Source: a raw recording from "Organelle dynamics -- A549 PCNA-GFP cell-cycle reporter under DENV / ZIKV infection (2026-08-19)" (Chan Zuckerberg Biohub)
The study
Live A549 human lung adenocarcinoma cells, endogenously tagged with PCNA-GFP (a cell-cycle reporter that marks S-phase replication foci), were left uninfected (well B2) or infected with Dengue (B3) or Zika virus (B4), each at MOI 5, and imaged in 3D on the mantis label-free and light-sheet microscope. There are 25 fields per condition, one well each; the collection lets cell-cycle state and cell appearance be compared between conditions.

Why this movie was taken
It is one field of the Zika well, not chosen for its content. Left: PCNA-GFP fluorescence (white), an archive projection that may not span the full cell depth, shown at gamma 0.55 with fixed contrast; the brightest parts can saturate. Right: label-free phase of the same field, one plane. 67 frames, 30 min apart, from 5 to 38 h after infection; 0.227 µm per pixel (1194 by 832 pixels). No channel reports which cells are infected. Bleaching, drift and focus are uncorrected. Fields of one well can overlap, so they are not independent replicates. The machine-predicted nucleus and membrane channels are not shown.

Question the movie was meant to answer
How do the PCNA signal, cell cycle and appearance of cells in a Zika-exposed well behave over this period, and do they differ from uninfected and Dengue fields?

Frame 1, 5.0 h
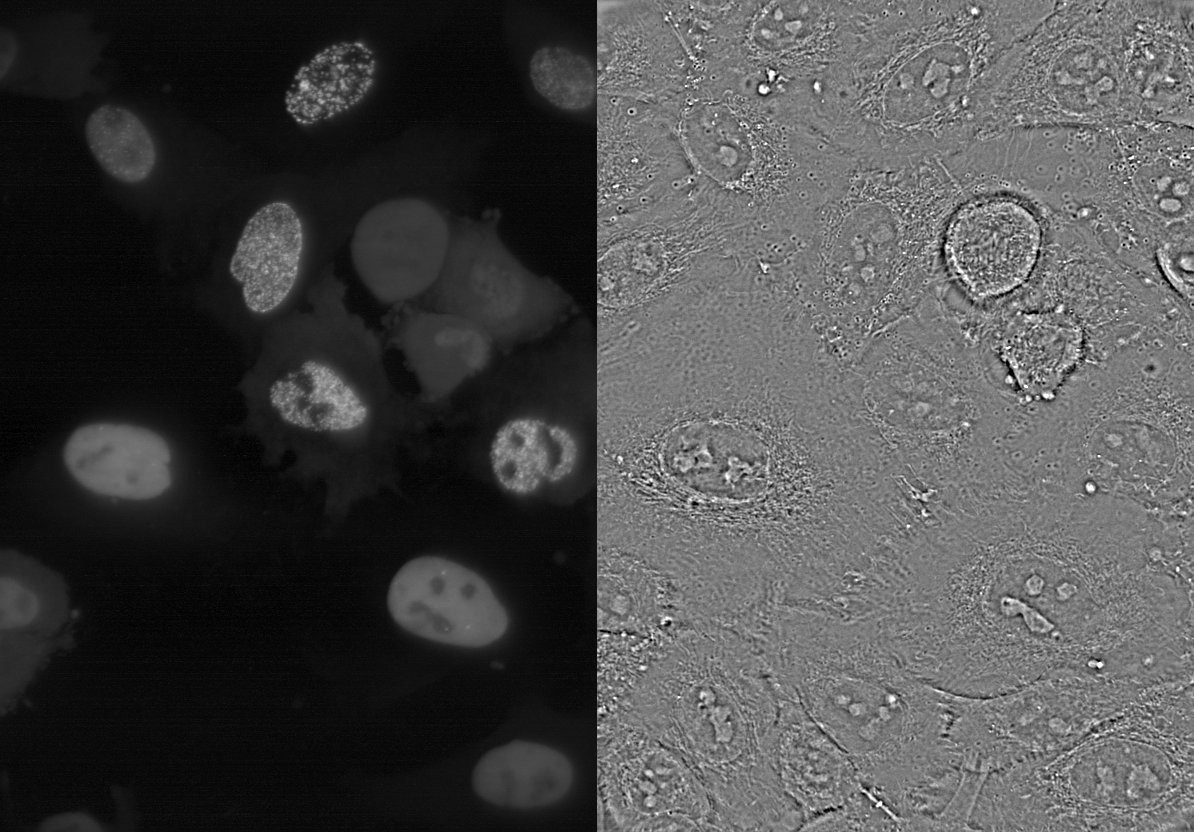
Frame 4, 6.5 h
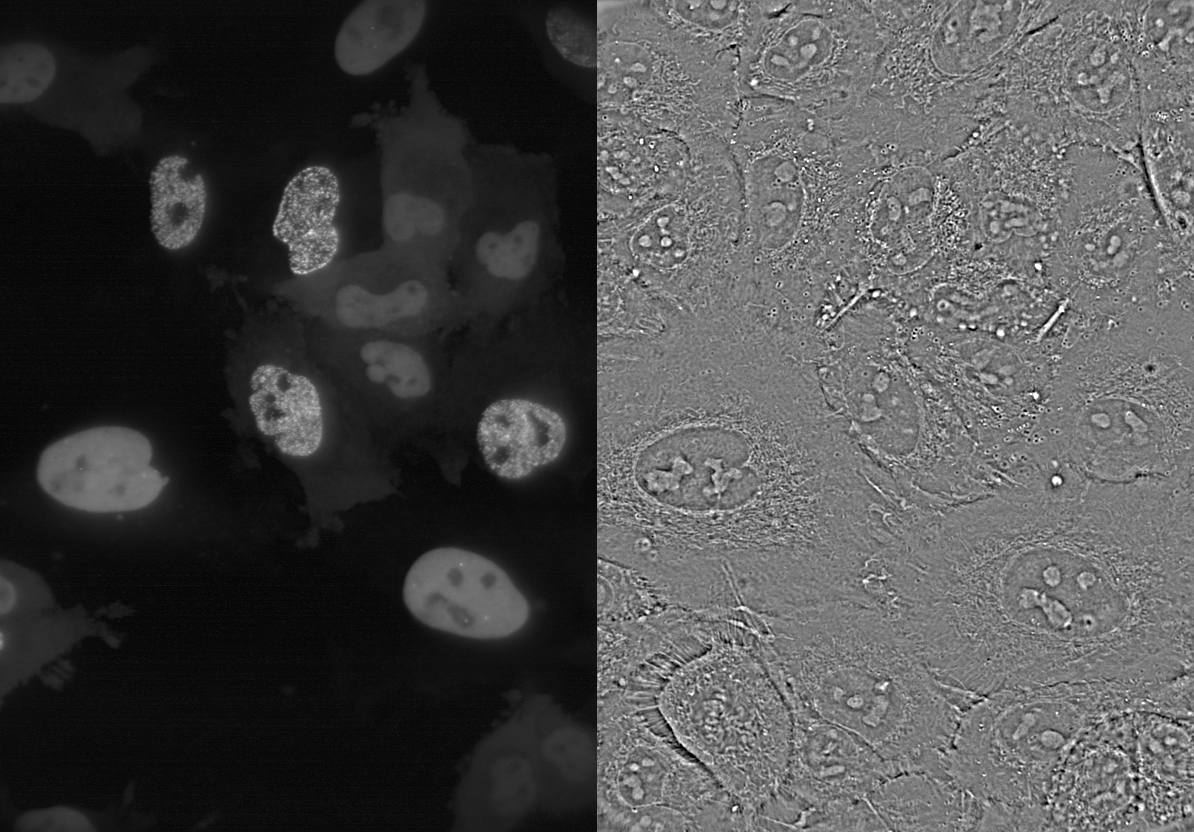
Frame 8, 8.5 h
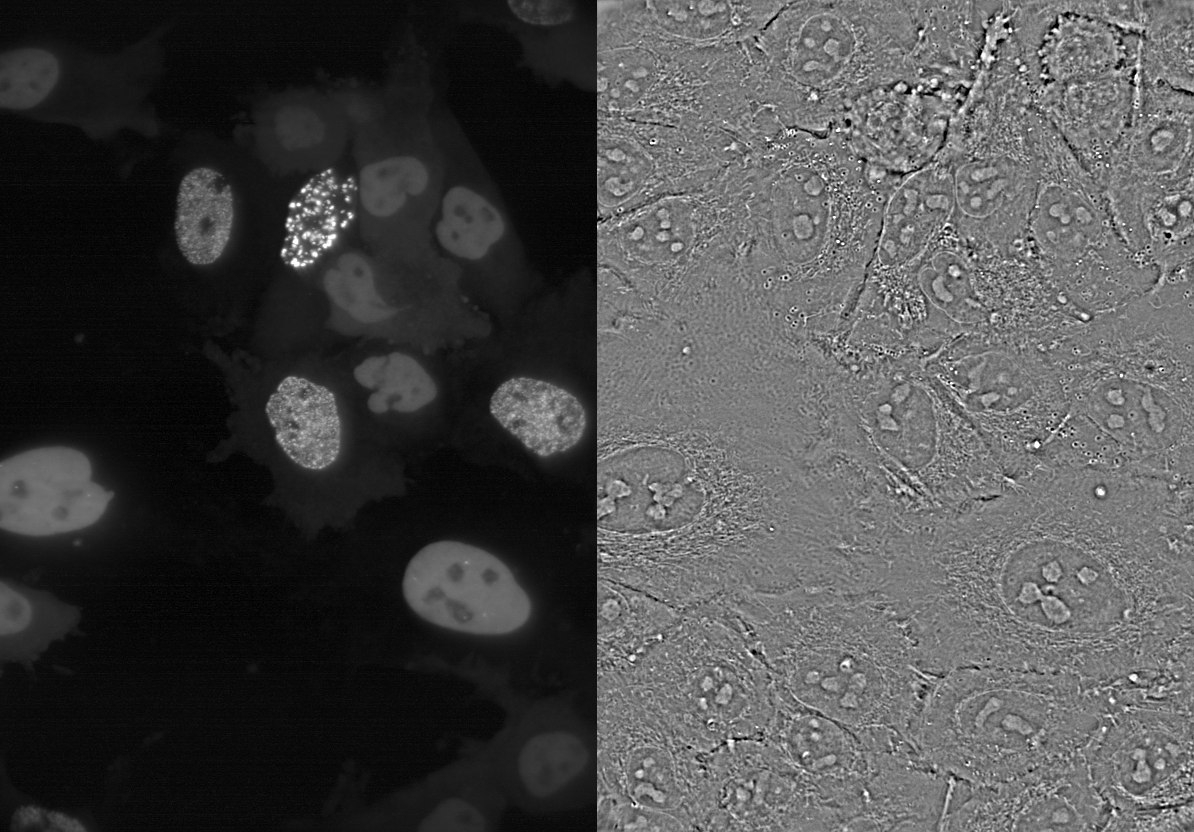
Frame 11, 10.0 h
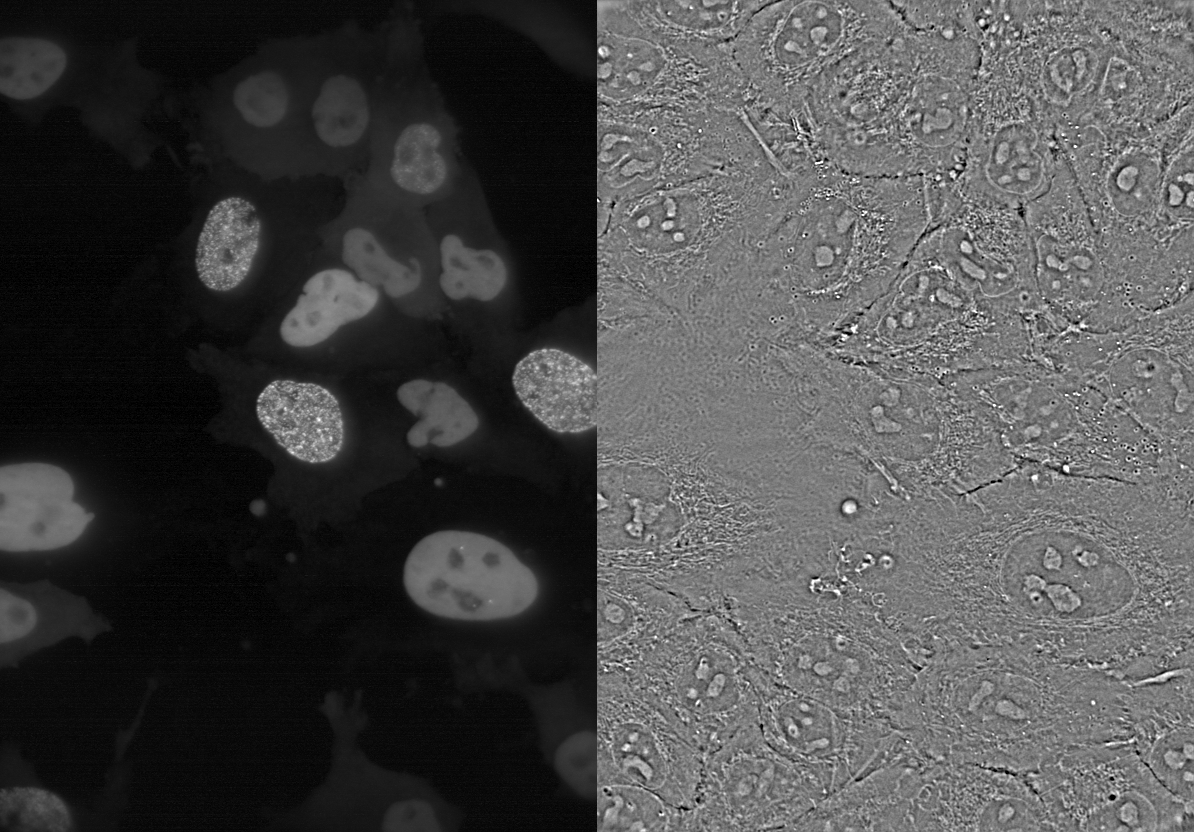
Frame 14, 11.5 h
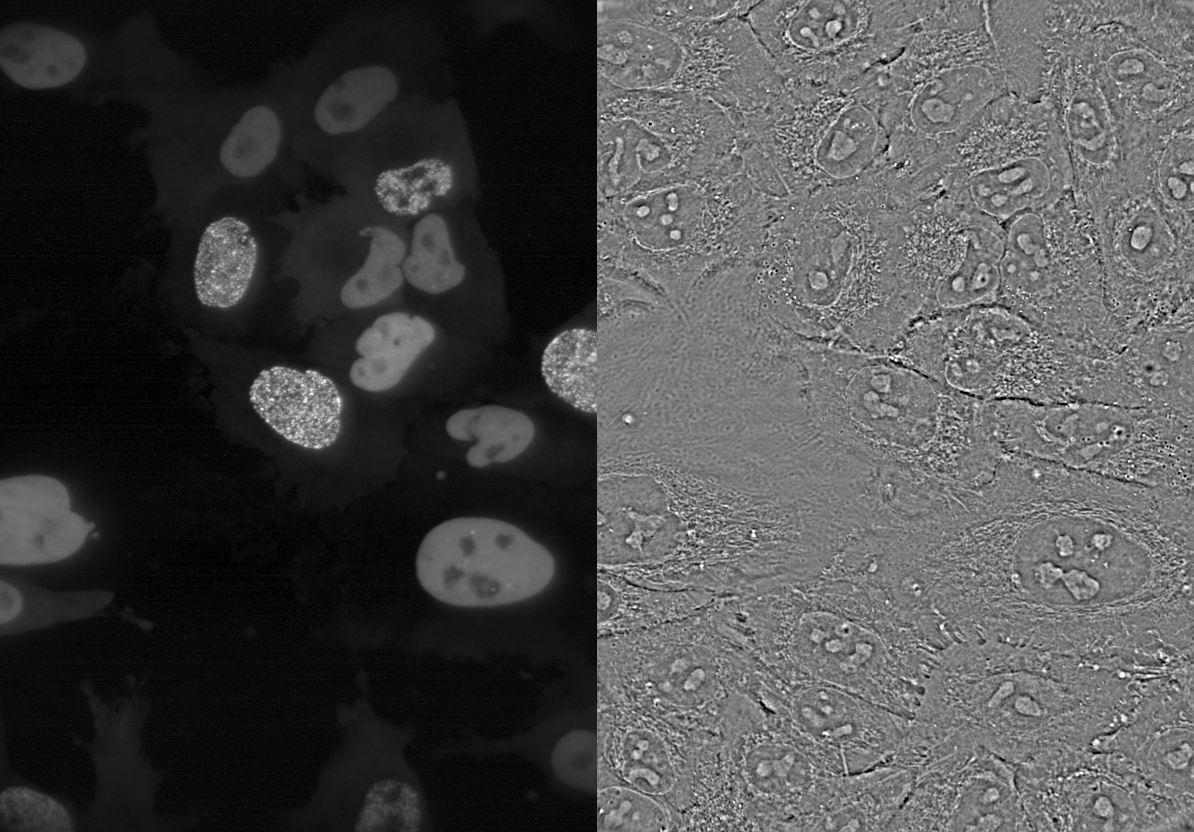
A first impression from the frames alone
G1 appears to lengthen or fail in cells born later in the movie, with sisters sometimes splitting between cycling and not cycling. The four young cells seen in or just after mitosis at 5 h showed foci between 10.5 and 13.5 h, so their G1 was about 5.5 to 8.5 h. One of the pair born near 8.5 h showed foci by 14 h while its apparent sister stayed even. Of the cells born near 12.5 h, one did not show foci until about 28 h (roughly 15 h) and the other fragmented by 32.5 h with no S phase seen. Neither 18 h daughter reached S before death or the end of the movie. A cell at the right edge born near 17.5 h entered S at 26 h, so the trend is not uniform. Notes that continued S entry argues against a complete block miss this gradual change. Infection, p21 induced by damage inherited from the mother, light dose, crowding or medium depletion could each cause it.

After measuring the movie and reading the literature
Later-born cells start copying DNA later
In one Zika-well movie, 6 of 8 cells born in the first hours were seen to start copying their DNA within about 8 hours but only 2 of 9 born later were seen to start at all; long waits and split sisters also occur in uninfected wells, and whether the virus adds to the delay is not settled.

After division a cell either commits again to copying its DNA or lingers in G1, sometimes for a day. The first reader saw daughters born late in this Zika field lingering longer. That is there. I followed 17 daughters of nine mothers, with a foci index on a subset. Of eight born before 9 h, six entered S after 5.25 to 8.25 h, one left the field, and one stayed even for at least 25 h. Of nine born later, two were seen to enter, after 8.5 and 15.25 h; four of the other seven were followed only 5 to 6.5 h. With censoring, entry by 8.5 h falls from 84% to 20%; grouped at 9 h, two-sided p=0.04, but 0.17 if the cut is at 13 h. Sister splitting rests on one pair of eight. The cell fragmenting near 32 h appears to be an 18 h daughter, not the 12.5 h one.

The cause is untested: no p21, damage, infection or reduced-light measurement exists. Controls settle only part. In three uninfected fields, 11 of 32 daughters spent over 12 h in G1, against 5 of 17 here, and 2 of 14 pairs split (lineages). So long G1 and split sisters need no virus. The dependence on birth time is a different matter. Controls lean the same way (one-sided p=0.052), but late against early is p=0.185 two-sided, no single field is significant, and 0007 is flat. The refutation condition is met for the phenotype and not for the trend.

A viral contribution therefore stays open. Early births enter S alike (7 observed, 6.9 expected), while late Zika births lag (2 of 14 observed, 6.55 expected, p about 0.03, two Zika fields; 0.018 with an uncertain lineage added). Against it: p=0.22 for this movie alone, slope difference p=0.075 to 0.21, choices made after seeing the data, one well per condition, and death in the second Zika field. I give it 22%, a shared drift 55%, chance 20%.

The phenotype is established: about a fifth of A549 cells turn CDK2-low after mitosis, p21-dependently; in RPE1, 14% of pairs split; glucose-starved mothers pass on p21 that stops daughters. The projection may miss depth, but even nuclei stay sharp beside bright S nuclei, so it is an unlikely source. The record has no paper and reports no G1 timing. Lineages from all 25 fields per condition, with death as a competing outcome, would decide.

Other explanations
1. Infection adds a G1 delay or failure in cells born after about 9 h (~22% for the birth-time part). For: early births match controls (7 observed, 6.9 expected S entries, two Zika fields); late births lag: 2 observed of 14 daughters, 6.55 expected, p=0.03-0.035, and adding the uncertain 0070 lineage gives 3 observed, 7.95 expected, p=0.018. Against: main movie alone p=0.22; slope difference p=0.21 and 0.075; post hoc, several tests, one well per condition, no infection label, death as informative censoring.
2. Chance from few mothers and short follow-up (~20%). For: 9 mothers, correlated sisters, cut-point dependent p (0.013 to 0.17). Against: the sign survives dropping any mother.
3. Light dose against crowding against medium depletion: variants of part (b), not separable here; no reduced-light well exists in this set.
4. Missed foci from bleaching, focus or projection (<3%). The projection may not span the cell depth, so foci outside it could be lost; against, even nuclei show sharp nucleoli and stay even for tens of frames while neighbours show bright foci. Display gamma was inverted for the index.

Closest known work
Nearest: PMC11876327 (opened, passages). A549 with PCNA and a CDK2 sensor; about 21% in the text (14/48 in the legend) become CDK2-low after mitosis, p21-dependent; p21 loss shortens A549 G1. Same cell line and long-G1 phenotype; no virus and, in the passages read, no birth-time trend.
PMC5364389 (opened, passages): RPE1; of 64 pairs 70% both cycle, 16% both arrest, 14% one arrests; ascribed to maternal S-phase damage. Same sister splitting; other cell type, uninfected only.
PMC10359942 (opened, passages): mothers under glucose withdrawal finish the cycle and daughters turn quiescent through inherited p21. A precedent for later-born cells failing; the stress is imposed.
PMC9606669 (opened, passages): Zika in A549, DNA-PKcs limits spread; no G1 timing in the passages read.
PMC5133962 (abstract start, a check, not opened): Zika activates p53 targets in neural progenitors.
PMC12738901 (abstract, a check, not opened): light dose alters mitotic timing, not G1.
Left as new: only the unproved possibility that Zika adds delay in late-born A549 cells.

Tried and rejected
A first tracker with a small nucleus-area limit lost most nuclei, fixed in a check. Dengue 0069 was too crowded for a lineage table. The re-fused Zika 0070 pair (failed cytokinesis) was left out. An uncertain 0070 lineage entering S near 34.5 h was left out; I first expected including it to weaken the Zika-control gap, but it did not. My first view that the birth-time trend was itself shown in controls did not survive the two-sided test (p=0.185) and is narrowed. Bleaching as the cause was rejected.

